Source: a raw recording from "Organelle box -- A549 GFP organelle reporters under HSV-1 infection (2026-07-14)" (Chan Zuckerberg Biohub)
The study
Live A549 human lung adenocarcinoma cells, each well carrying one GFP-tagged organelle marker, are left uninfected or infected with mCherry-tagged herpes simplex virus 1 (HSV-1) at MOI 3 and imaged on a spinning-disk confocal every 3 h.

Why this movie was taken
It is one uninfected control field (well B2) out of 18 control and 32 infected fields with this marker, and was not chosen for what it shows. Top left: GFP, labelled EDC4 (P-bodies) by the archive; the name is doubtful, as the pattern matches ATG101 (autophagosome formation sites) on other plates and two lines may have been swapped. Top right: label-free phase, one plane. Bottom left: virus mCherry channel, one plane; no virus was added to this well. Bottom right: Hoechst (DNA), one plane. GFP is a maximum projection that may not span the whole cell depth. Seven frames, at 0, 3, 6, 9, 12, 15 and 18 h after virus was added to the infected wells; 0.351 µm per pixel. Fluorescence has gamma 0.7 and fixed contrast, so bright parts can saturate; bleaching, drift and focus are uncorrected. Cells can move, divide or detach unseen between frames.

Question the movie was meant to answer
Without virus, how do the GFP marker, the cells and their nuclei look over 18 h, as a baseline for the infected wells?

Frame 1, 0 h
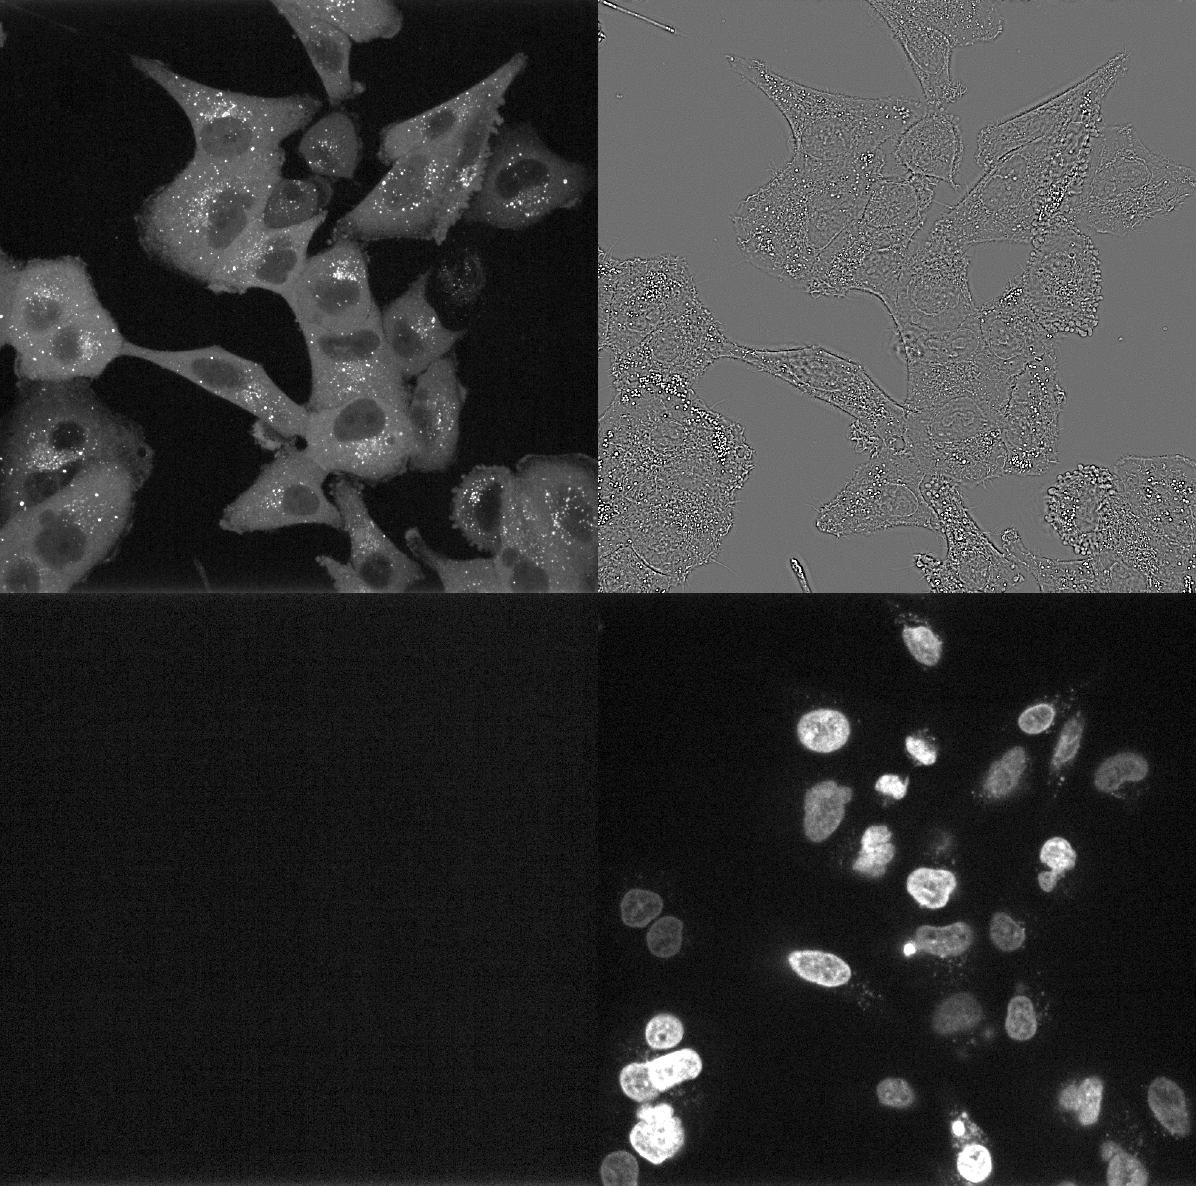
These A549 cells are uninfected lung carcinoma epithelium, adhering in loose islands with open substrate to spread, migrate and divide into. Their GFP-tagged protein is split between a diffuse cytoplasmic pool, largely kept out of the nuclei, and many small puncta, often concentrated beside the nucleus. If the tag is on EDC4, the puncta are P-bodies, where decapping factors condense with untranslated mRNA; if it is on ATG101, they are probably sites where the ULK complex starts autophagosomes. Their appearance here cannot settle which. HSV-1 is known from other work to reshape both mRNA turnover and autophagy, so this well probes how much the puncta, cells and nuclei change without virus.

At 0 h the population is viable but mixed. Most cells are flat, with granular cytoplasm and thin protrusions. Three cells carry rows of round blebs along their margins: a narrow cell in the upper island, a narrow cell at the lower island's edge, and the one cell with little GFP. Blebbing can mean cortical contraction, incomplete spreading or early stress. Two small, touching cells in the upper island have compact, ragged, strongly stained nuclei and already hold some puncta, as expected of sisters just out of mitosis. Other nuclei range from smooth ovals to lobed forms, consistent with an aneuploid tumour line, and Hoechst signal varies widely. A few compact, intense DNA bodies are probably micronuclei or apoptotic debris. No metaphase or anaphase is visible, and the mCherry channel is at background, as expected without virus.

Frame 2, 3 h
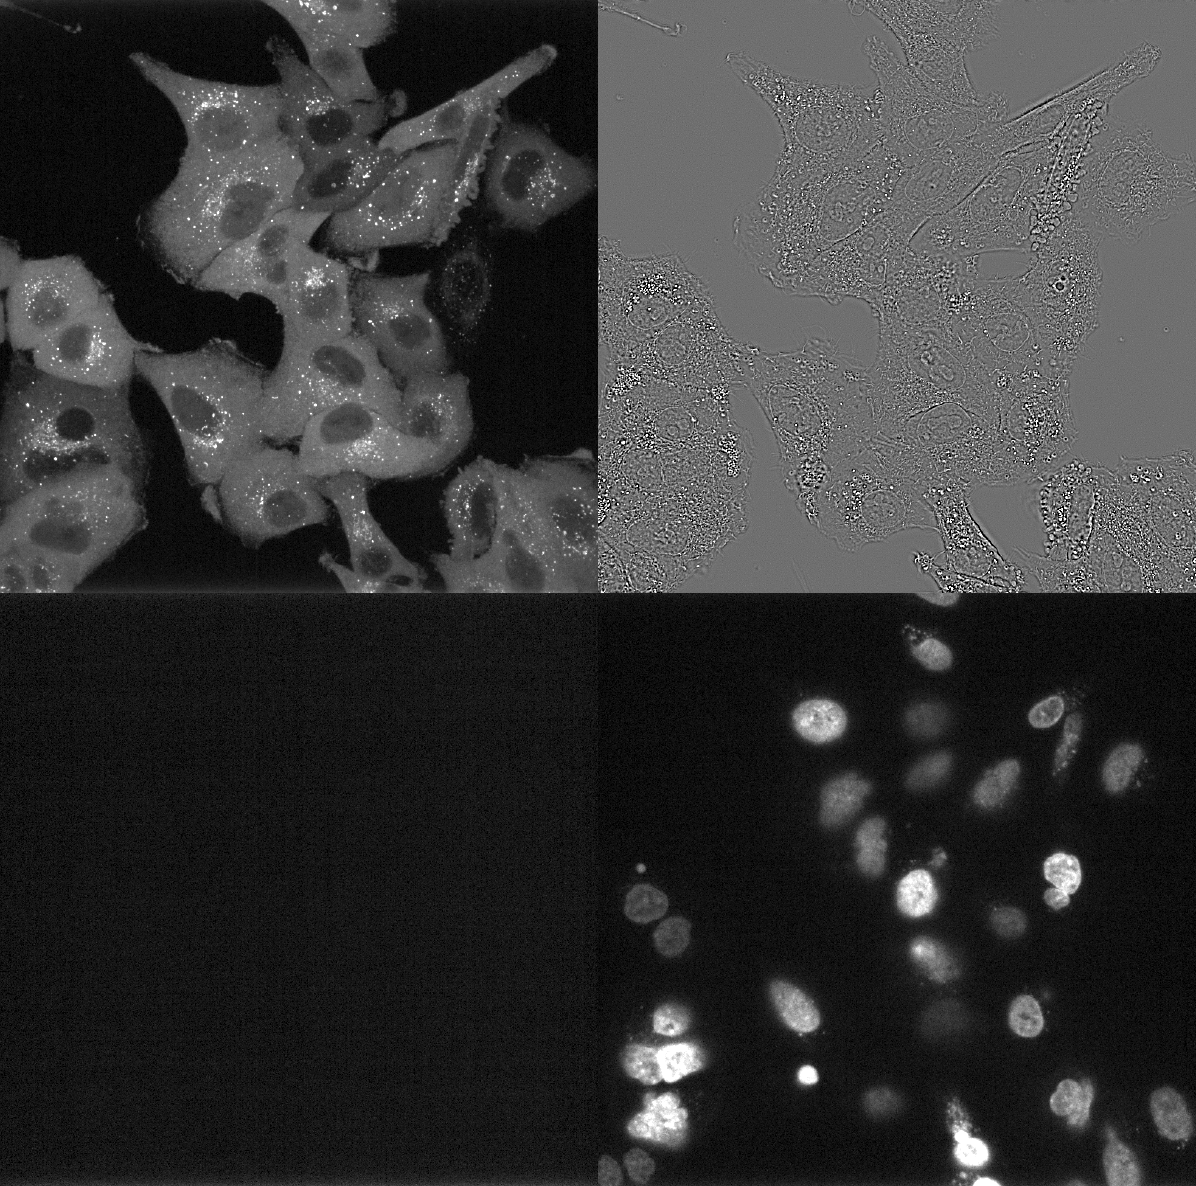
The uninfected cells are migrating and spreading into open substrate while keeping their puncta. The clearest change is in the two small neighbouring cells of the upper island. Their compact, ragged nuclei are now about half again as large in outline, smoother and dimmer, and both cells lie flat with GFP clearly excluded from the nuclei and puncta gathered at one side. This fits sister cells decondensing their chromatin, re-expanding their nuclei and re-adhering in early G1. Softer focus exaggerates the dimming and hides chromatin texture in many nuclei.

The low-GFP cell has stopped blebbing and flattened, so its blebs were reversible; the narrow cells of the upper island and the lower edge are still blebbing. The spindle-shaped cell bridging two islands has broadened into a polygon and its nucleus has turned, probably as actin-driven protrusion and new adhesions redistributed tension. A compact, intense DNA body inside a granular, vesicle-filled mass now lies near its edge, probably an apoptotic remnant, though its origin is uncertain.

GFP puncta remain numerous and often perinuclear over a diffuse cytoplasmic pool, at about the same density per cell area as at 0 h; cell-to-cell differences persist. mCherry stays at background.

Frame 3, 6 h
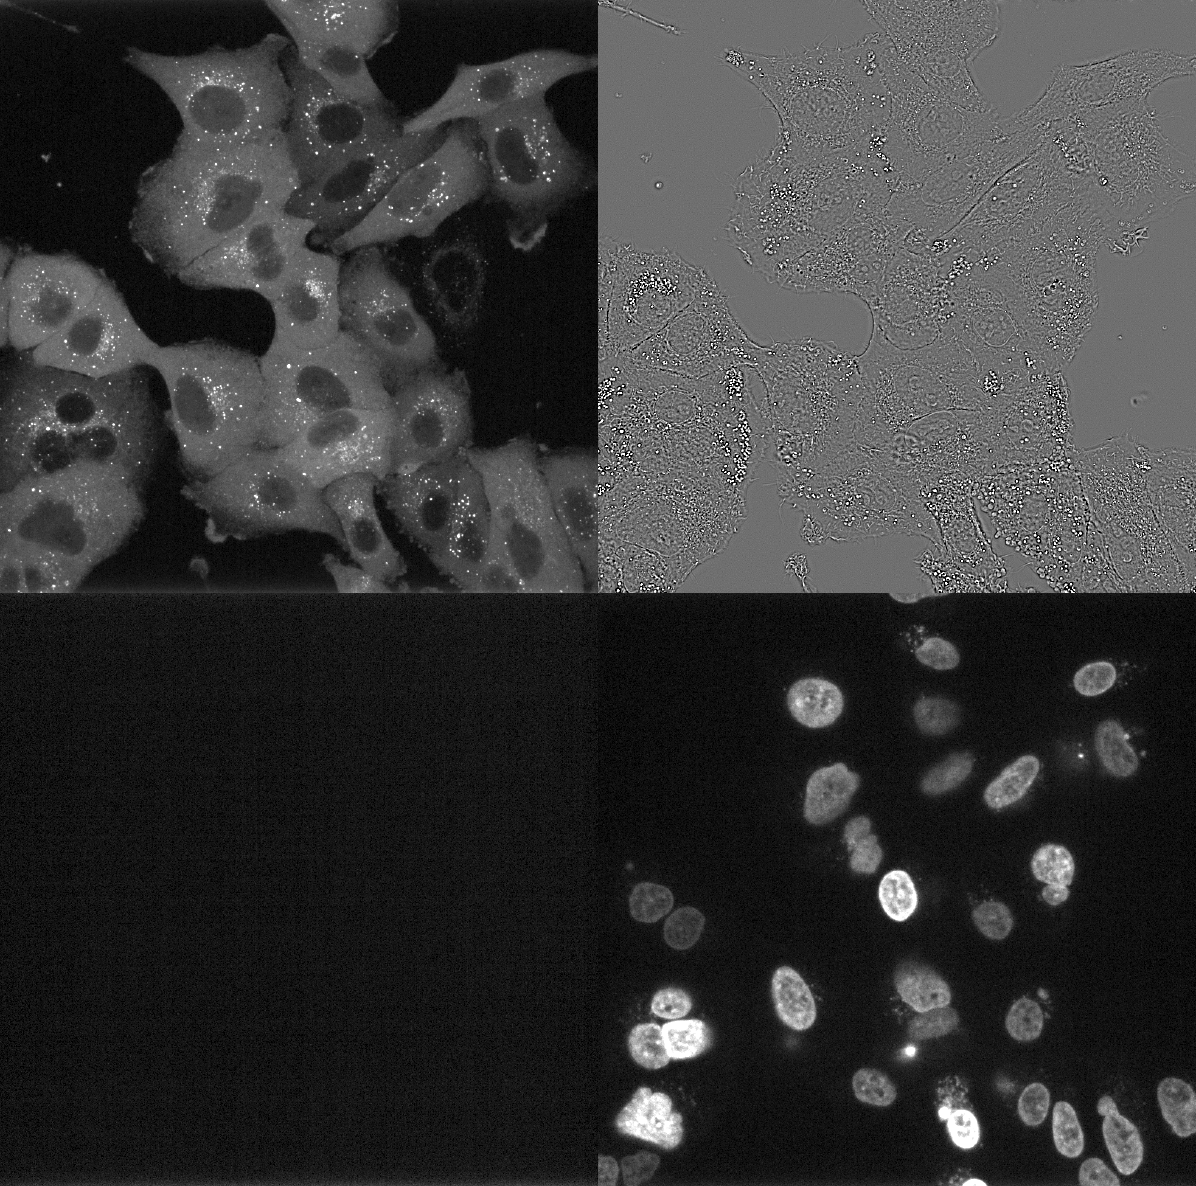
The uninfected cells keep spreading and rearranging, probably through actin-driven protrusion and new adhesions, with no clear mitosis. At the lower island's edge, the narrow blebbing cell with overlapping nuclear lobes has flattened and lost its blebs, and two separate oval nuclei now lie in similar, dim GFP cytoplasm. This could be a binucleate cell, recently divided sisters or two cells that had overlapped; their boundary is unclear.

In the upper island, the other narrow blebbing cell is gone from its place. A granular patch in phase, with a DNA fleck in faint haze, remains there while neighbours spread around it. It probably died and shrank, though movement out of focus is possible. Blebbing has thus ended in flattening for one narrow cell and probable death for the other. The compact DNA body beside the bridging cell has faded to haze, but its granular mass is still there in phase, so it has left focus rather than cleared.

Three nuclei share one cell at the far side, with puncta gathered between them, perhaps around a centrosomal region. Puncta elsewhere stay numerous, but their density has fallen by about a fifth since 3 h, from 38 to 30 per 1000 µm² of cell, as cells flatten over more substrate. Two other uninfected fields also lose density over these first 6 h, so easing of handling stress or imaging effects may contribute. Sharper focus, rather than chromatin remodelling, probably explains the clearer nuclear texture. mCherry stays at background.

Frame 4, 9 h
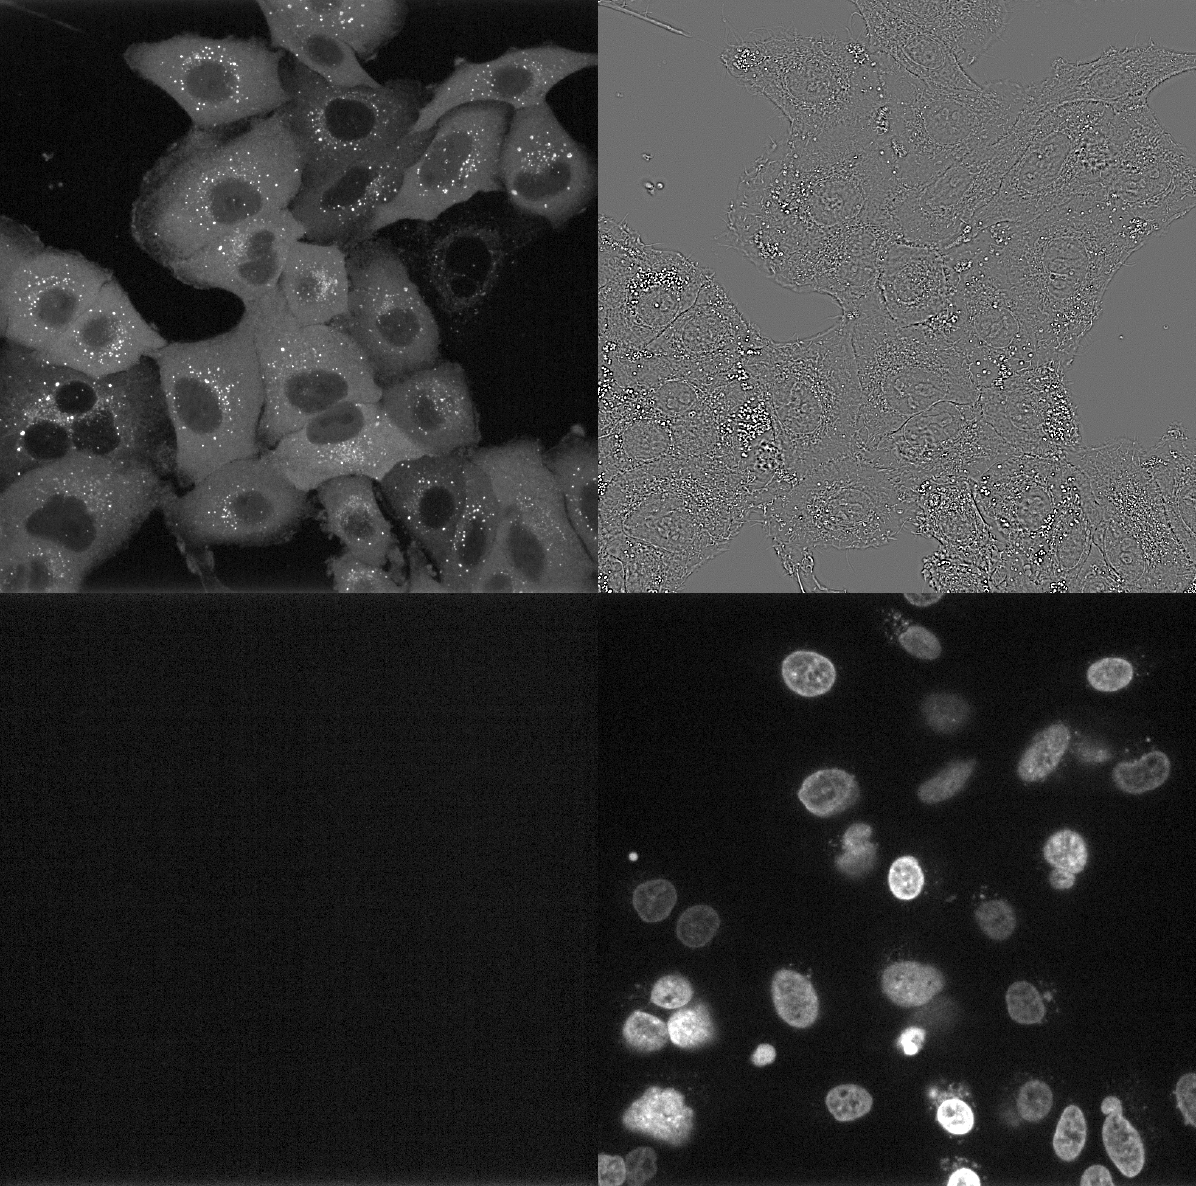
The uninfected cells are closing gaps inside the islands while opening others, as adhesive epithelial cells do when they migrate without a fixed direction. The notch between the islands narrows and the trinucleate cell meets its neighbour. Higher up, two cells pull apart at one side, and the lower one spreads a broad, thin margin, probably an actin-rich lamella. One nucleus at the far edge is bean-shaped again, as it was at 0 h, and its hollow faces the cell's cluster of puncta, as if pressed by a centrosome or Golgi region or by changing cytoskeletal tension.

A small, narrow cell at the lower edge of the group keeps the round, intensely stained nucleus and granular, Hoechst-speckled cytoplasm it has had since 0 h. Such a steady state argues against rapid death, though chronic stress is possible. The DNA body beside the former bridging cell is sharp again, still inside its granular mass, so that remnant has persisted. Another body, a small speck below the central nuclei at 6 h, is now a larger, lobed mass; either it has turned into focus or a corpse is settling. A granular patch and faint DNA haze still mark where the narrow blebbing cell was lost. All this suggests low background death with slow clearance.

One of two closely apposed central nuclei dims in Hoechst but keeps its GFP-excluded outline, so it has left focus rather than been lost. Puncta density is unchanged since 6 h, no mitosis is clear, and mCherry stays at background.

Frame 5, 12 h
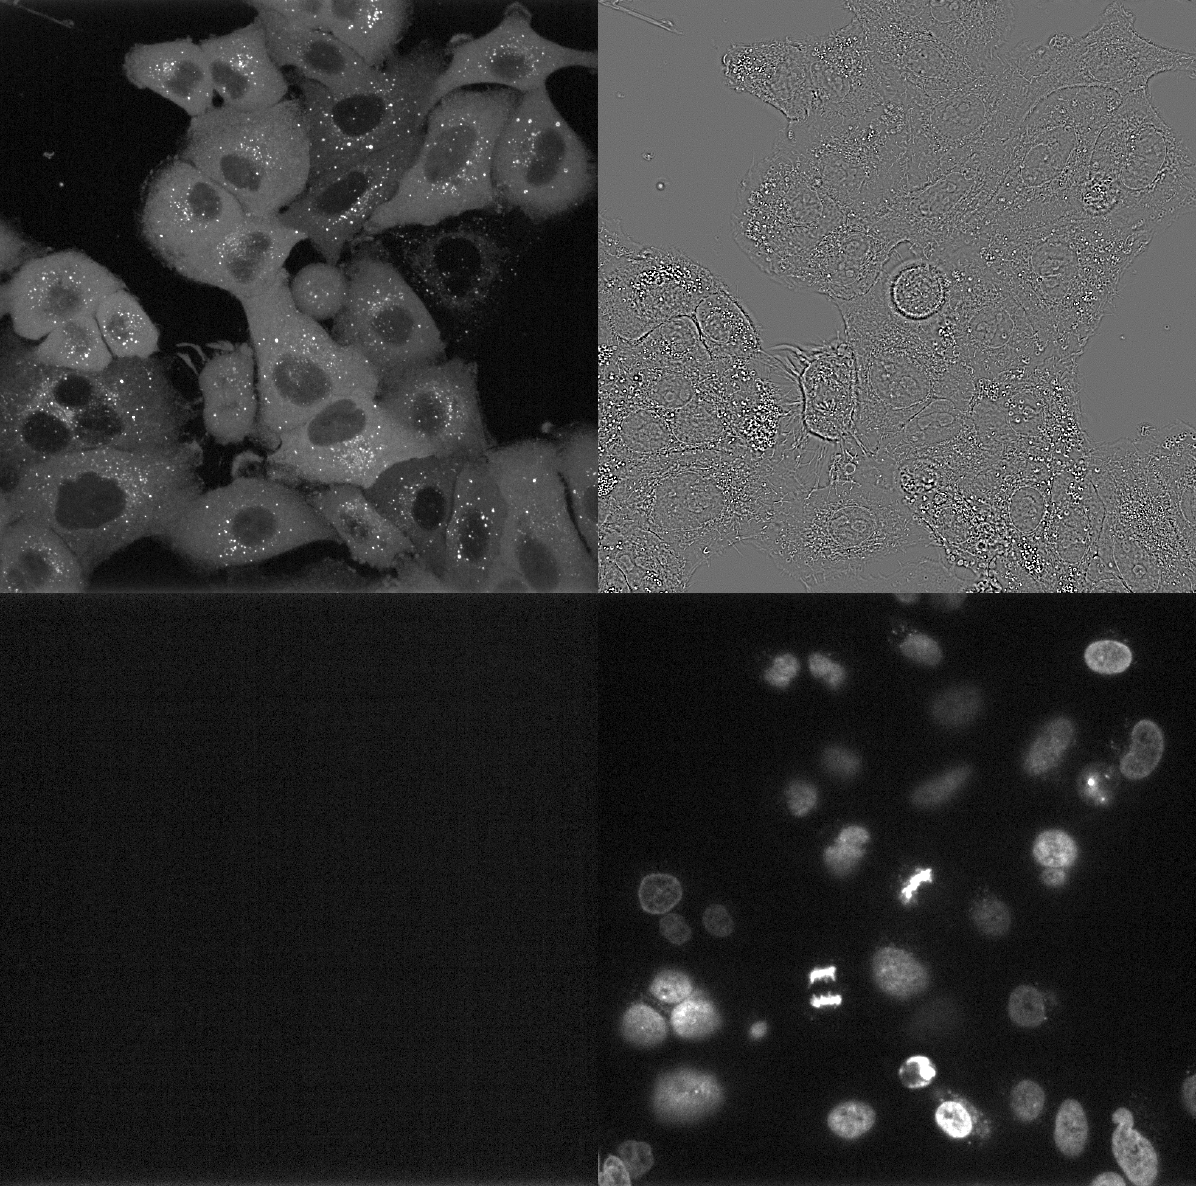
The uninfected cells are now clearly cycling, and several stages of division are visible. A small central cell has rounded up with its chromosomes in a compact, slightly tilted metaphase plate. A nearby polygonal cell has contracted, leaving retraction fibres and open gaps, and holds two parallel anaphase chromatid sets. At three other sites, single cells have been replaced by pairs with smaller nuclei, fitting divisions completed within 3 h.

Both mitotic cells show mostly diffuse GFP with few puncta: about 7 detectable in the metaphase cell against 30 at 9 h, and 13 in the anaphase cell against 47. The signal is no longer excluded from a nucleus, as expected after envelope breakdown. Mitosis may dissolve the puncta, but incomplete projection of tall cells could hide some. The daughter pairs have puncta. Mitotic loss is known both for P-bodies (PMC3534667) and for early autophagy sites (PMC7138195), so the marker's identity stays open.

The small ragged cell has spread, which further weakens the case that it is dying. The lobed DNA body below the centre now has crescent-shaped, condensed DNA and is probably an apoptotic corpse. A second corpse is clearer in the upper island: where the narrow blebbing cell was lost, a compact, granular round body with bright DNA specks lies against its neighbours, with no GFP of its own above theirs, which supports death over loss of focus. mCherry remains at background.

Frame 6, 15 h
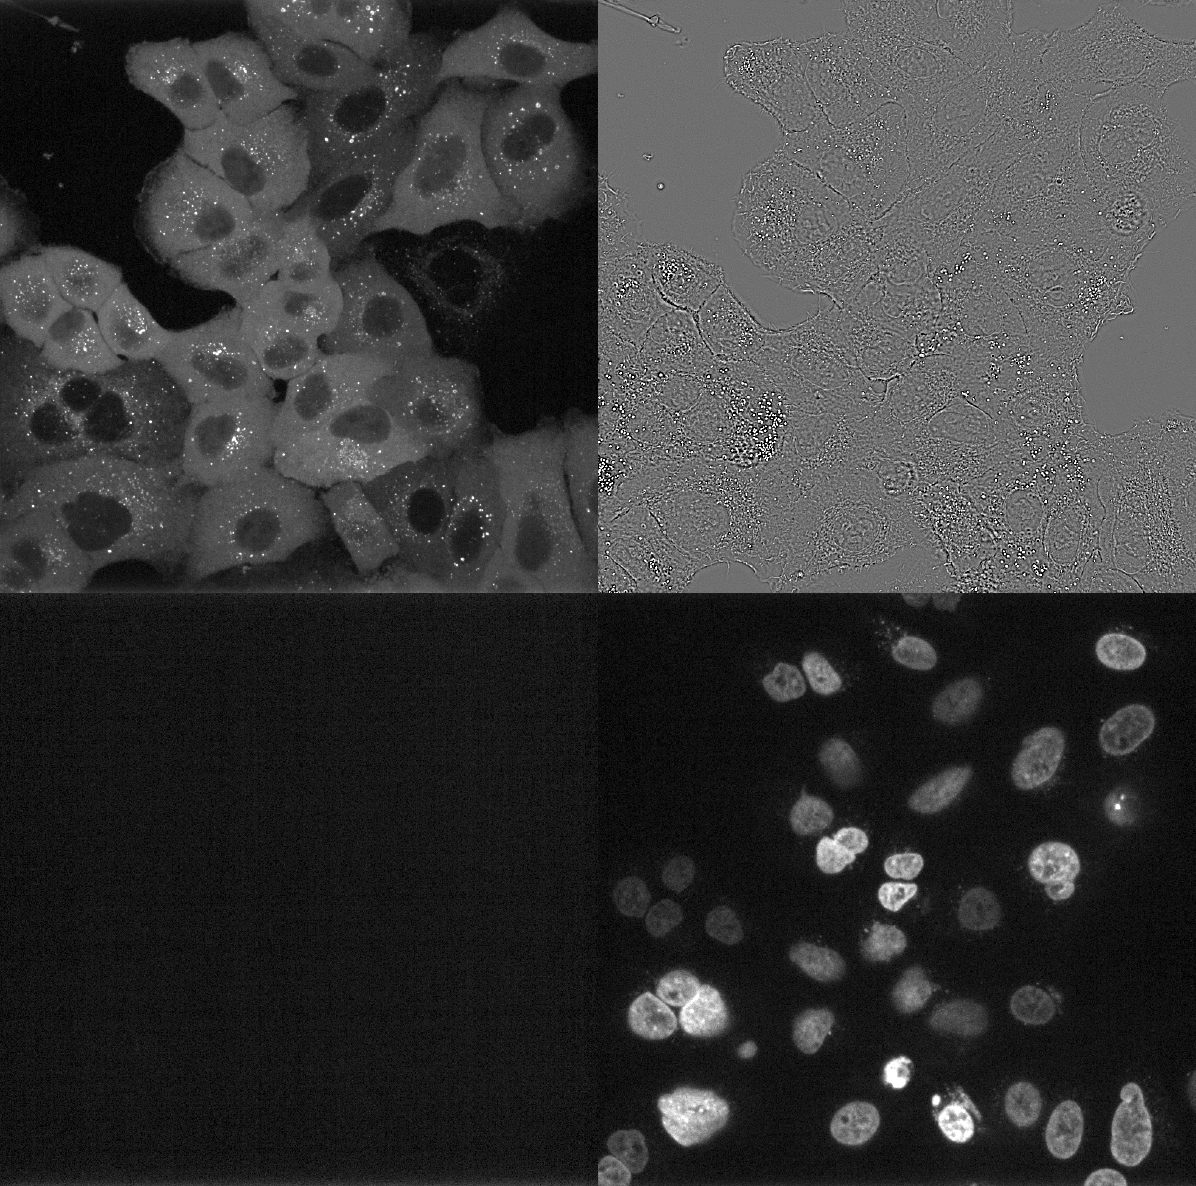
The uninfected cells have pushed through a cluster of divisions and are re-spreading as G1 daughters. The metaphase cell is now two small, closely apposed cells whose compact nuclei still stain strongly, while the anaphase cell's daughters have larger, dimmer nuclei and have flattened across the old gaps, joining the islands. This fits their head start in decondensing chromatin. Two further divisions probably occurred unseen: a large central nucleus has been replaced by two smaller ones, and the small-cell cluster on the left island now holds four nuclei instead of three.

The daughters of both mitotic cells have puncta again, often clustered beside the nucleus, and GFP is once more excluded from their nuclei. The anaphase cell's daughters together hold about as many as their mother did at 9 h, while the younger metaphase daughters have regained roughly half. Puncta therefore return within 3 h of mitosis, which supports reversible dissolution, although flattening also makes puncta easier to detect.

The bean-shaped nucleus is oval again, so that deformation was reversible. The crescent-shaped DNA body keeps about the same outer size but its DNA is now patchy and fills the body, consistent with a late apoptotic corpse or one that has turned. The granular corpse in the upper island also persists, so dead cells are not quickly cleared. mCherry remains at background.

